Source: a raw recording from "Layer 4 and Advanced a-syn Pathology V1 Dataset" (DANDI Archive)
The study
Alpha-synuclein preformed fibrils (PFFs), which seed Lewy-like aggregates, were injected into mouse primary visual cortex (V1), and neuronal calcium was imaged in vivo there months later.

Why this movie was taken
It is one of many runs, spontaneous or visually stimulated, collected to follow V1 activity after injection; it was not chosen for its content. Live Scnn1a-Cre:GCaMP8s mouse 1780, 5 months after injection; the file does not say whether it got fibrils or was a control. The run is labelled DG, read as drifting gratings; stimulus times are not stored. Two-photon imaging of GCaMP8s, mainly in layer 4 excitatory neurons: it brightens when they fire and does not label aggregates. Left: fluorescence, fixed contrast. Right: same field, dF/F above each pixel's 30th percentile in this clip, black 0% to white +55%; fine speckle is noise, embossed edges are tissue motion. Raw frames 348-947 of 1500, recorded at 10 Hz, four averaged per frame (0.4 s), so fast events are blurred; 150 frames, 0-59.6 s of the clip. Rigidly aligned, smoothed; bleaching uncorrected. Scale not recorded; view may be rotated or mirrored.

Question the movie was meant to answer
Which cells or areas of this field change in fluorescence during the run, when, and are changes shared or individual?

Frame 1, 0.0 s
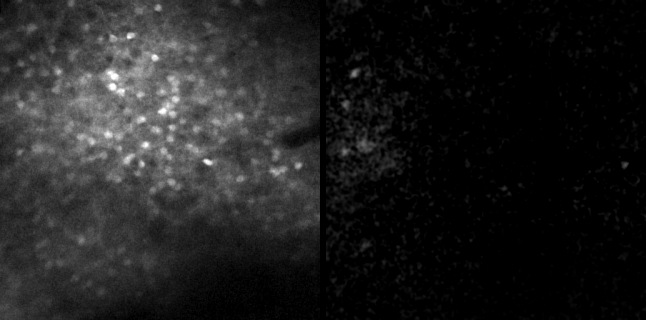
Layer 4 excitatory neurons are the main input stage of V1: thalamic axons carrying retinal signals drive them, they excite one another, and they pass activity up to layer 2/3, while local inhibition keeps firing sparse and brief. When a neuron spikes, calcium enters through voltage-gated channels and binds GCaMP8s, which brightens within tens of milliseconds and dims over some hundreds as calcium is pumped out. The haze between somata is neuropil, the pooled signal of dendrites, axons and out-of-focus cells. Fibril-seeded aggregates could disturb excitability or synapses, but this mouse's treatment is unknown and the indicator does not show aggregates, so the run can reveal only who is active, when and with whom.

At this moment the network is mostly quiet. Many somata are visible in the fluorescence, yet nearly all sit at baseline in dF/F, so their brightness reflects expression, focus or resting calcium rather than current firing. The exception is a patch at the flank of the labelled field away from the dark, probably vascular, shadow: neuropil there is weakly raised, with a few soma-sized spots within and beside it. This is probably modest local activity, perhaps the tail of an earlier response. One isolated spot near the opposite edge suggests a cell active on its own.

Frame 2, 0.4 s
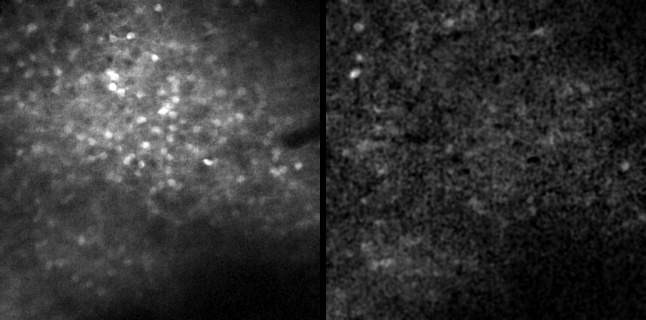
The network moves from near silence to a weak, shared rise within one 0.4 s step. Fluorescence climbs about 12% across almost the whole labelled field, including the sparser cells beyond the main cluster, and the rise shows least in the dim corner with few labelled cells. Most somata do not stand out from the neuropil around them, so this looks like many dendrites and axons receiving input together rather than strong firing by many cells. Common thalamic drive, from a grating or a change in arousal, could produce it; in V1, neuropil activity is known to be highly coherent over at least 200 µm [PMC5519560]. The soma at the cluster's vessel side, one of the brightest, keeps its own fluorescence almost unchanged and so looks dark against the rise, as a silent cell would. The cells keep their positions and contrast, so a shift in focus is a weak explanation, though a single step cannot exclude a general change in brightness.

Individual activity continues on top: a cell at the flank brightens further, two neighbours along that edge join it, and the lone cell near the opposite edge stays active. The earlier flank patch no longer stands apart, so its local activity has probably faded or been overtaken by the wider rise.

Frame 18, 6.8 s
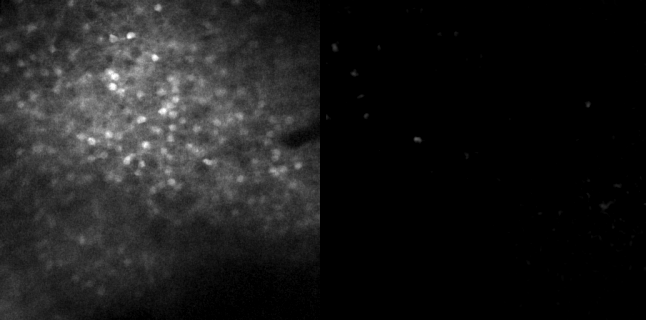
Layer 4 cells take turns being active over these seconds, on top of strong shared swings. The bright vessel-side soma, dark in dF/F at 0.4 s, flares at 2.0-2.4 s and no longer stands out by 3.6 s, as expected for a short spike burst. Around 2.4 s several flank cells and the neuropil around them also rise, probably through shared local input. Different flank cells then lead: one peaks at 3.2-3.6 s, and another is active from 4.0 to 6.0 s, strongest at 5.2 s.

Field-wide neuropil waxes and wanes throughout, with brief pulses at 4.0 and 5.2 s that lift the whole field by about 14-15% of baseline, so the rise at 0.4 s now looks like part of this fluctuation, not a distinct response.

At 6.8 s the field falls about 10% below baseline, so almost every pixel turns black, even in the poorly labelled corner. The fall is modest, and somata keep their pattern and fall slightly less than the neuropil around them. A pause in widespread synaptic input could explain it; the tissue slides slightly around this time, so movement may add to it, and a general change in brightness cannot be excluded. One cluster cell that lit at 6.4 s still shows through the dip and probably fired.

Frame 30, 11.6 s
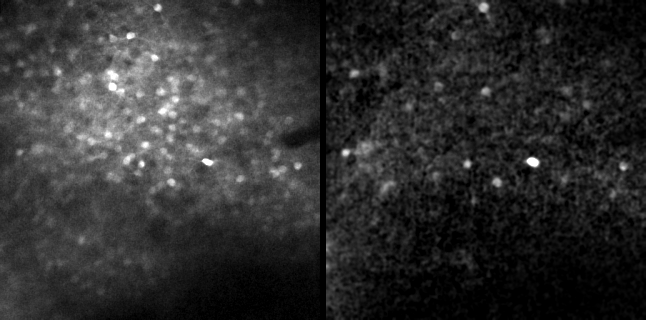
Layer 4 firing now concentrates in a few cells with their own time courses, then spreads to more of them. By 7.6 s the field is back near baseline, so the dip at 6.8 s was brief, and a vessel-side cell fires at 7.6-8.4 s. The bright soma that burst at 2.0-2.4 s is silent at 9.2 s, active by 9.6 s, strong by 10.0 s and still bright at 11.6 s. GCaMP8s should decay well within that time, so the cell probably kept spiking. A neighbour deeper in the cluster peaks at 9.2 s, weakens, and peaks again at 10.8 s, suggesting two bursts. One flank cell is active at 10.0 and 10.8 s; another builds gradually to 11.6 s beside raised neuropil. These cells hold their signal while the field dips at 10.4 s, so their firing does not follow the shared swings.

At 11.6 s several scattered somata join a modest field-wide neuropil rise. Nearly all somata brighten or hold steady relative to 10.8 s, so shared drive, such as a grating exciting similarly tuned cells, is a reasonable reading. The persistent cell, active before this change, is the safest evidence of firing.

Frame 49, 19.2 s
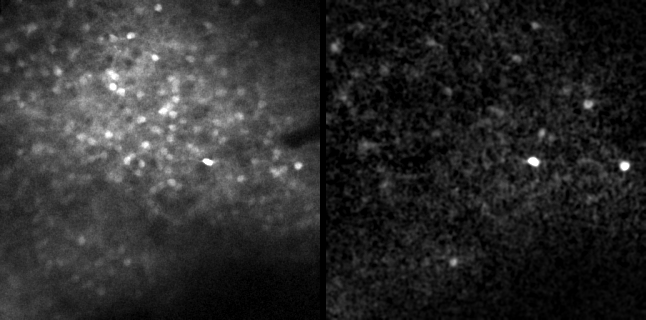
Layer 4 activity becomes local and then sparse again. At 12.8 s, neuropil on the flank away from the vessel rises together with several somata, while the vessel-side tissue stays low. That patchiness favours shared local input, thalamic or recurrent, over a whole-field depth shift. By 14.0 s the neuropil has largely fallen back and a different flank cell leads. Other flank cells follow at 15.2-18.0 s, and this edge is nearly quiet by 19.2 s.

The persistent cell is active in every sampled frame, weaker at 12.8 and 16.8 s and strong again at 14.0-15.2 and 19.2 s. This supports repeated bursts on continued firing rather than one slow decay. A cell deeper in the cluster stays bright from 11.6 to 15.2 s, then fades. One beyond the cluster near the vessel brightens at 15.2 s and more strongly at 19.2 s, in raw fluorescence too. Repeated gratings could drive such recurrences, but without stimulus times intrinsic bursting or changing arousal remains possible.

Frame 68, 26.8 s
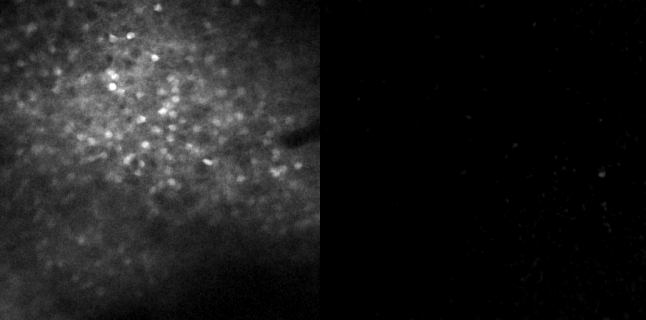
Prolonged firing in the persistent cell winds down, while layer 4 activity passes to other small groups. That cell stays strong through 22.8 s, apart from a brief weakening at 20.8 s, weakens at 23.2 s and no longer stands out at 24.4 s, so its drive has probably ended or inhibition has caught up. The cell near the vessel drops by 20.8 s and then only partly recovers, so the two need not share one input.

At 20.4 s neuropil rises locally at the edge opposite the poorly labelled tissue while the cluster centre falls below baseline, and several flank cells are active. At 21.6 s two somata at that edge flare, both of them active earlier around 17.6-18.4 s; one remains clear through 24.0 s. A vessel-side cell active at 19.2 s returns at 24.4 s, suggesting recurrent input.

The whole field dips at 23.6 s, by about 7%, and again at 26.8 s, by about 8%, which blackens nearly the whole dF/F view. Somata keep their positions and relative contrast at both times, which gives no sign of a depth shift. Reduced input shared across the neuropil is a plausible reading, but a general change in brightness would look similar. The persistent cell's decline precedes the second dip.

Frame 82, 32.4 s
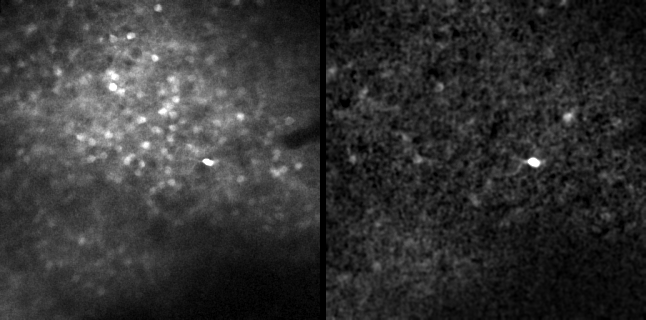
One layer 4 neuron on the vessel side of the main cluster takes over, probably through sustained spiking. It is the same cell that burst at 2.0-2.4 s and fired at 9.6-23.2 s, now restarting. It emerges at 28.8 s as the field recovers from the dip, which was deepest at 27.2 s at about 11% below baseline, weakens briefly at 29.2 s and is strong again by 29.6 s. It then stays near the top of the display to 32.4 s, so its true peak is unknown. Raw fluorescence rises too while neighbours stay near baseline, so the change belongs to this cell. At 32.4 s thin processes are visible beside the soma, probably proximal dendrites where back-propagating spikes admit calcium.

A cell in the sparsely labelled tissue follows its own course: faint at 27.6 s, strong at 28.8-30.0 s, then fading.

Neuropil rises first in the vessel-side tissue at 31.6 s, then across most of the field at 32.4 s, when another soma toward the vessel flares. The spread from one region suggests real input to the tissue rather than a uniform artefact. The dominant cell led this by 2-3 s, so its drive is at least partly individual.

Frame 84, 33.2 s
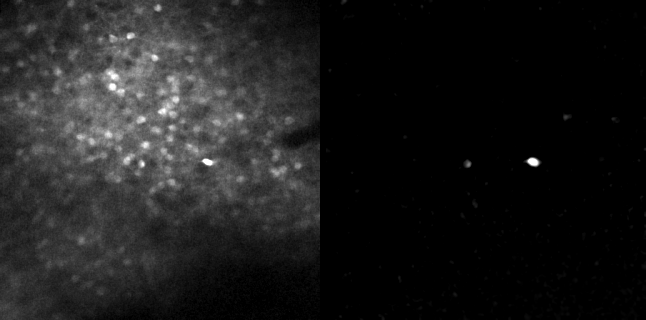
The dominant layer 4 neuron keeps its calcium high while the signal around it falls, so its firing probably continues independently of the field. Its soma stays at the top of the dF/F display and bright in fluorescence through 33.2 s. That makes more than 3 s of strong signal, longer than one brief burst should leave behind, although saturation hides whether it is still rising or already decaying.

The neuropil rise of 32.4 s is gone by 32.8 s, and by 33.2 s the field lies about 8% below baseline, including the poorly labelled corner, so nearly every pixel turns black. Somata neither move nor change in relative contrast, so the frames give no sign of a depth shift; a fall in input shared by the neuropil would fit, and a general change in brightness is not excluded. The dominant cell's processes fade into the same fall. The soma toward the vessel fades across both steps, by more than its surroundings, so its burst is probably ending.

A different soma in the cluster, active earlier at 9.2-16.4 s, emerges at 33.2 s. It brightens in fluorescence while the tissue around it dims, so it is probably firing.

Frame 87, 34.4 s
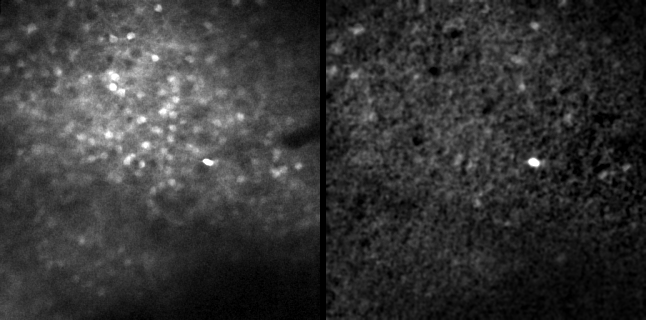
The dominant neuron outlasts another field-wide swing, so its calcium load is clearly its own. Its soma stays at the top of the dF/F display through dip and recovery, extending its strong signal to about 5 s. Continued spiking best explains that duration, as GCaMP8s should have decayed after a single burst, though saturation still hides any slow decline.

Elsewhere, layer 4 tissue stays below baseline at 33.6 s, recovers by 34.0 s, and shows a broad neuropil rise of about 11% by 34.4 s, with a few modestly raised somata on the flank away from the vessel. Some somata look dark against it because they keep their own baseline while the neuropil around them rises. That is what silent cells should do when input reaches the surrounding dendrites, and it does not require the tissue to change depth.

The other cluster soma, seen at 33.2 s, stays about 20-25% above its own baseline through 34.0 s, well above its surroundings. By 34.4 s the neuropil has risen to meet it, so its short burst is probably over.

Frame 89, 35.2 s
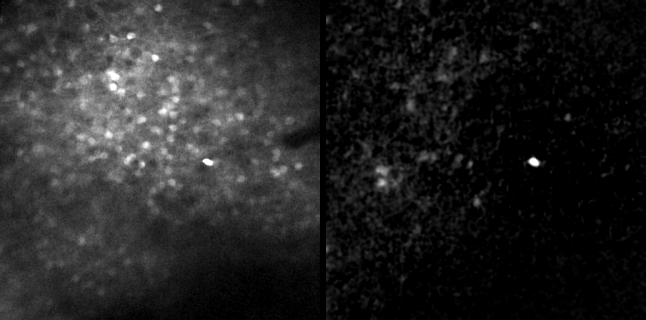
A small group of layer 4 neurons on the flank away from the vessel becomes active, while signal falls elsewhere. Neuropil there is patchily raised at 34.8 s, and two adjacent somata brighten at 34.8 s and stand out by 35.2 s. Local thalamic or recurrent input reaching dendrites and driving a few cells to spike could explain this. Because the pair began to rise before the surrounding signal fell, firing is likelier than unmasking. A soma at the cluster's lower-labelled border, faint at 34.4 s, also strengthens at 34.8 s and is weaker by 35.2 s.

By 35.2 s the field mean is back near baseline, with vessel-side tissue about 3% below it and the flank about 4% above. This graded fall would fit input persisting longest on the active flank. The tissue also slides slightly sideways over these steps, so movement may contribute.

The dominant neuron remains at the top of the dF/F display, now for nearly 6 s, so its sustained firing probably continues independently of both changes.

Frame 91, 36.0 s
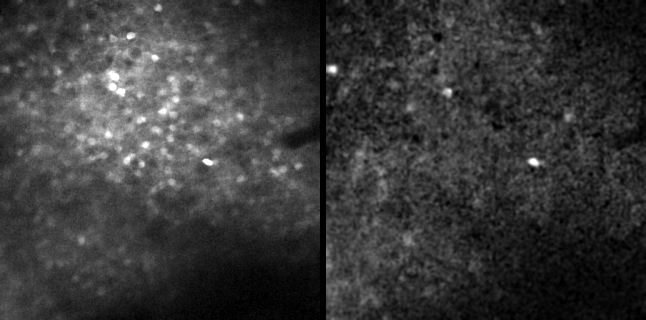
Two layer 4 neurons start individual bursts as the tissue returns from its dip. One lies at the far edge of the flank away from the vessel, the other beside the brightest somata of the main cluster. Both are faint at 35.6 s, then flare within 0.4 s and brighten in fluorescence, well above the surrounding rise, so they are probably spiking.

The flank pair weakens by 35.6 s and no longer stands out at 36.0 s, as does the border soma, which fits short bursts.

Neuropil rises across nearly the whole field at 36.0 s, by about 12% of baseline and least in the poorly labelled corner, probably as many dendrites and axons receive input together. Several somata, including one of the brightest, look dark against it because their own fluorescence stays at baseline, so these cells are probably silent while the neuropil around them is active.

The dominant neuron remains bright, with no measurable change in its soma signal, so it is probably still firing.

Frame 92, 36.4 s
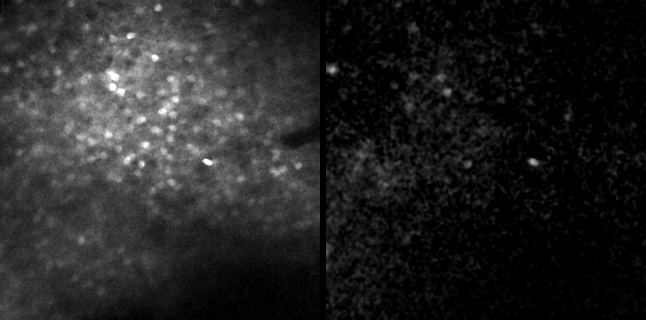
The dominant layer 4 neuron's calcium signal finally drops out of saturation after about 7 s, probably because its firing is easing. Its soma still stands far above its surroundings. The neuropil around it falls in the same 0.4 s step, but a similar or larger fall of the surroundings at 32.4-33.2 s left this soma saturated, so the shared change alone is a poor explanation.

The field as a whole returns to about baseline, and the fall is again graded, as at 35.2 s: vessel-side tissue sinks slightly below baseline, while the flank away from the vessel stays weakly above it. Neuropil activity lingering on the flank would fit; little sideways movement accompanies this step.

The two neurons that flared at 36.0 s dim but remain distinct, consistent with calcium outlasting short bursts. One soma at the cluster's lower-labelled border now stands out, but its own fluorescence has not changed; the surrounding haze has simply fallen away from it, so this is not yet evidence of new firing.

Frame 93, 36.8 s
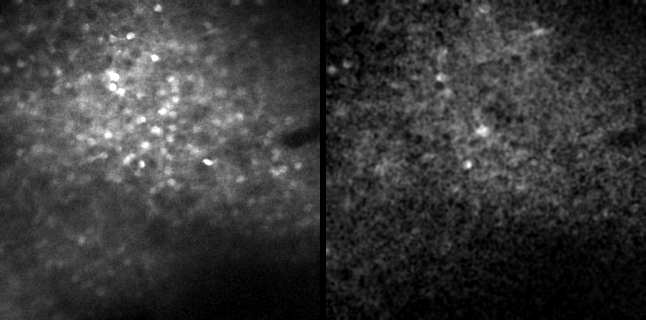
The dominant layer 4 neuron's long calcium episode now appears to end or pause, while two other neurons become active. Its soma falls close to the surrounding dF/F level in 0.4 s, although it remains visible in fluorescence. It had stayed bright through earlier field-wide rises and dips, and it now falls as its surroundings rise. A halt in spiking with GCaMP8s decay is therefore the likelier cause.

The border soma that was only unmasked at 36.4 s now more than doubles its fluorescence rise, so it has probably started to spike. Another soma deeper in the cluster flares in both fluorescence and dF/F, probably starting its own burst.

Neuropil rises broadly again, by about 12% of baseline and least in the poorly labelled corner, as expected of shared input. One of the brightest somata looks dark beside a bright neighbour because its own fluorescence hardly changes while the neuropil climbs around it. Of the two neurons that flared at 36.0 s, the one at the far flank edge keeps fading; the other is lifted slightly, by no more than the neuropil around it.

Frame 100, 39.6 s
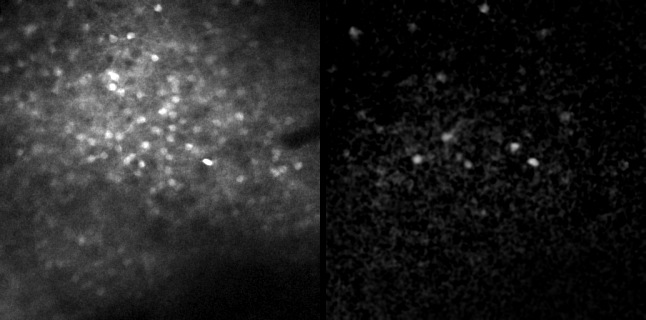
Layer 4 firing passes through a sequence of single neurons. The border soma reaches the top of the dF/F display at 37.2-37.6 s, then dims over about 2 s, as expected if spiking tapers off. The deeper soma fades sooner and no longer stands out by 38.4 s, so the two overlapped without following one time course.

The dominant neuron fires in two episodes: a modest rise at 37.6-38.0 s, weakening at 38.4 s, then a saturating flare at 38.8-39.2 s that far exceeds the rise of its surroundings. Renewed bursting fits best, so its low signal at 36.8 s was a pause rather than the end. A cell on the lower-labelled side of the cluster peaks at 38.0 s, a flank cell at 38.4 s and one at the far edge at 39.2 s, each separately timed.

At 39.6 s the neuropil falls back to about baseline over much of the field. Two cluster somata that emerge then brighten by roughly 20-25% in fluorescence while the tissue around them dims, so they are probably firing rather than merely unmasked.

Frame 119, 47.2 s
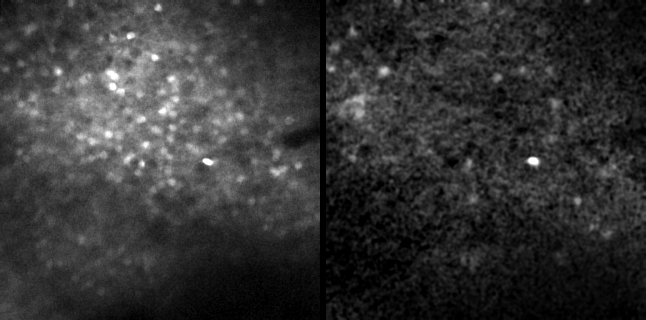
The dominant layer 4 neuron now fires in separate long episodes. It is bright from 39.6 to 43.2 s with a dip at 40.0 s, no longer stands out at 44.8 s, restarts at 45.6 s and is saturated again at 46.0-47.2 s. The pause falls when the field is near baseline and the restart precedes the rise at 47.2 s, so changing drive or excitability in this cell is the likely cause. Repeated gratings or intrinsic bursting could both do this.

A flank neuron follows its own course: moderate at 44.8 s, saturated at 45.2-46.0 s, dimmer at 47.2 s, with fluorescence rising too. One of the cluster somata that emerged at 39.6 s peaks at 40.4 s and fades by 41.6 s, and another cell, active since 38.0 s, persists to 42.0 s, so both were firing.

The shared signal stays uncertain. It dips about 4% below baseline at 40.0 s and again around 42.8-43.6 s, unevenly across the field, and rippled edges at 40.8 s show that tissue moved then. At 47.2 s, however, a flank neuropil patch rises nearly 19%, above a broad rise of about 10%, probably reflecting local synaptic input.

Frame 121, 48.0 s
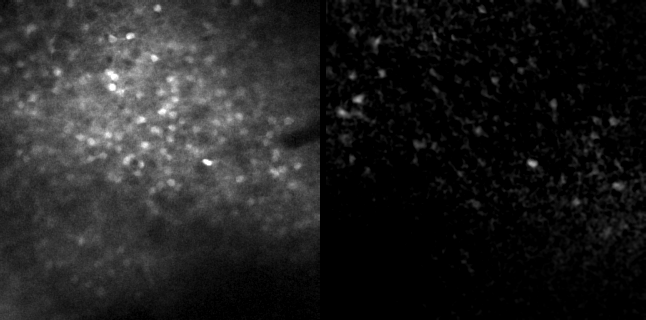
The dominant layer 4 neuron's firing probably slows as the shared signal drops. Its soma is still near the top of the dF/F display at 47.6 s and clearly dimmer by 48.0 s. It had stayed bright through larger drops of its surroundings, so slowing spikes are the likelier cause, although tissue movement now adds uncertainty.

The field falls from about 10% above baseline to 2% below it in two steps, most completely in the sparsely labelled region. Streaked dF/F at 47.6 s comes with one of the largest sideways slips of the clip, so movement is real here and may contribute, though a slip alone need not dim the whole field. At 48.0 s the vessel-side tissue keeps the most residual signal, not the flank as at 35.2 and 36.4 s, so these drops do not share one pattern.

The flank neuropil patch narrows to a compact soma at 47.6 s. That cell was already brighter than the patch at 47.2 s, so local input probably drove it to spike; a fainter neighbour at 48.0 s is less certain, as is a vessel-side soma that strengthens slightly at 48.0 s. The flank neuron saturated until 46.0 s continues fading, consistent with its burst having ended.

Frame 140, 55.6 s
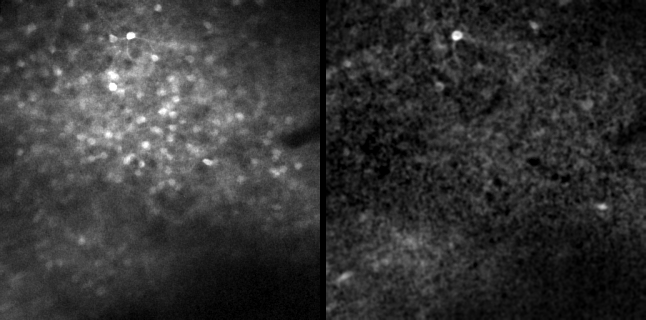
Layer 4 neuropil stays slightly suppressed for several seconds, then the field recovers and one neuron fires strongly. From 48.4 to 50.8 s the field lies mostly 3-5% below baseline, reaches about 11% below at 52.0 s and is back at baseline by 53.6-54.0 s. Repeated small slips of the image accompany much of this, so a bout of movement is likely. Whether the dimming comes from movement, from less input to the neuropil, or both, the frames do not show.

Single cells still stand out: one beside the vessel fires at 49.6-50.8 s and fades by 52.0 s. Another on the vessel side emerges at 53.2 s, and by 54.0 s a cell in the sparsely labelled tissue that was also active at 28.8-30.0 s. Both persist through recovery at 55.6 s, favouring firing. The dominant neuron has faded by 48.8 s and is dark against the 55.6 s rise, so this episode has probably ended.

At 55.6 s a soma at the cluster's border nearly saturates and thin processes appear in fluorescence too, suggesting a strong burst with calcium entering its dendrites. Neuropil rises broadly, about twice as much in a patch of the sparsely labelled tissue as in the cluster, probably through local input.

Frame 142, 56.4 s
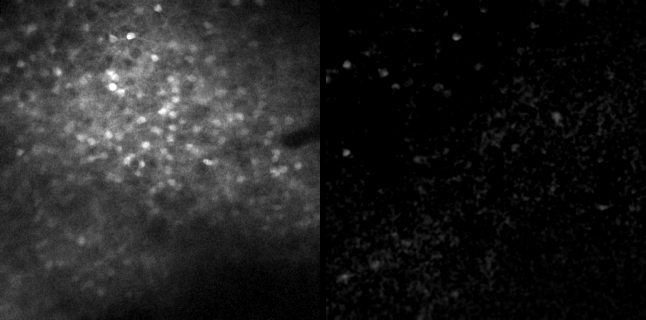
The border neuron's strong burst is probably ending. Its soma falls well below saturation by 56.0 s and its processes fade from dF/F while the surrounding neuropil is still raised, so calcium clearance after spiking slows explains this first drop. It dims again at 56.4 s, by somewhat more than the field around it.

Layer 4 activity passes to the flank soma that saturated at 45.2-46.0 s, which brightens at 56.0 s and still stands out, weaker, at 56.4 s. Because it appeared before the drop, it probably fired. Two fainter flank somata also predate the drop, so they too are not merely unmasked by it.

At 56.4 s the field falls from about 7% above baseline to 2% below it within 0.4 s, with little sideways movement and no change in the pattern of somata. A shared fall in neuropil input would fit; a depth shift has no support in the frame. Residual signal lies on the vessel side and in the sparsely labelled patch, and the flank is lowest. The vessel-side neuron, steady through 56.0 s, drops more than twice as far as its surroundings, so its firing has probably stopped.

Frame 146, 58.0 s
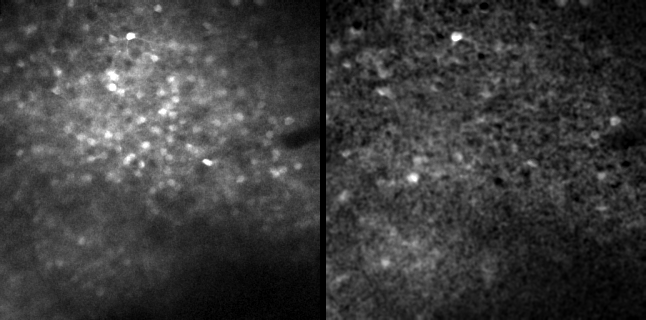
Layer 4 activity passes between single neurons while the field recovers unevenly. The flank soma that flared at 56.0 s fades by 56.8 s and does not return with the field at 57.2 s, so its burst has probably ended, though it rises modestly again at 58.0 s. The dominant neuron flares at 57.2 s and is dimmer over the next two steps, as expected after a brief burst; its long silence was another pause.

At 57.6 s a soma at the edge of the sparsely labelled tissue emerges on mildly raised neuropil and is near saturation at 58.0 s. Its neighbours rise far less, so individual spiking is likely. The border neuron weakens at 57.6 s, then saturates at 58.0 s with processes visible in fluorescence, suggesting a second burst.

Neuropil on the vessel side dips at 57.6 s while the opposite flank rises, as local input could do and a uniform brightness change could not. By 58.0 s nearly all tissue rises, about 14% on average and most in the sparsely labelled patch. Several somata look dark against it because they stay near their own baseline. The image slips slightly at 58.0 s, so movement may add to the pattern.

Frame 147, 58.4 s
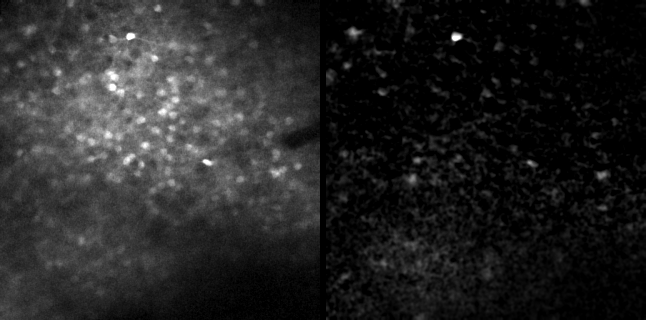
The border neuron keeps its calcium high while the signal around it collapses, so its second burst probably continues or has only just ended. Its soma stays saturated in dF/F at 58.4 s and bright in fluorescence, with a thin process still faintly visible there. The soma at the edge of the sparsely labelled tissue instead falls from near saturation to a weak spot in 0.4 s. The surrounding tissue drops too, but only about half as far, so its spiking has probably ended.

The field returns to about baseline from its sharp rise at 58.0 s: the main cluster and vessel side sink slightly below it, whereas the sparsely labelled tissue stays weakly above. The image slips by one of the larger amounts of the clip at this step, so movement may contribute, along with fading neuropil input. A flank soma brightens slightly in fluorescence while its surroundings fall, so it is probably firing, though the slip makes this less certain. A vessel-side soma stands out only because its surroundings fell, while another near the vessel disappears. The dominant neuron retains only a modest signal.

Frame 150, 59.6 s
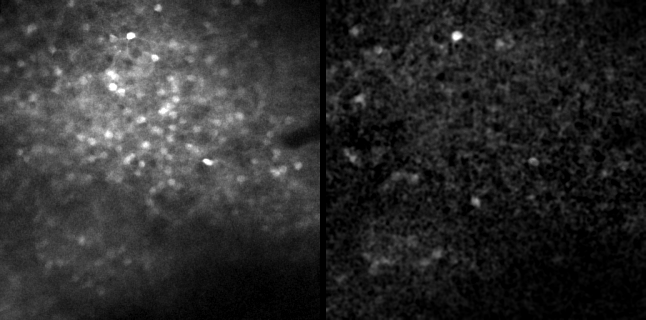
The border neuron probably keeps spiking to the end of the clip. Its soma signal falls by nearly half as the field dips at 58.8 s but stays well above its surroundings, then climbs back almost to saturation by 59.6 s. That is about 1.6 s since 58.0 s, longer than GCaMP8s should outlast one brief burst, and the final climb exceeds the recovery around it, which favours renewed firing.

At 58.8 s the field lies about 5% below baseline, the sparsely labelled tissue included, and by 59.6 s it is about 6% above it. The image slips again at 58.8 s, so movement may contribute. A cluster soma that stands out at 58.8 s, and the vessel-side soma from 58.4 s that is lost then, are therefore uncertain evidence. The dominant neuron is silent at 58.8-59.2 s and weakly active again at 59.6 s.

A soma between the cluster and the sparse tissue emerges at 59.2 s and strengthens; neuropil in the sparse patch rises little more than elsewhere. Over the run, the safest activity is individual and recurrent. The widely shared swings may be real neuropil input, with movement clear only in some of them.

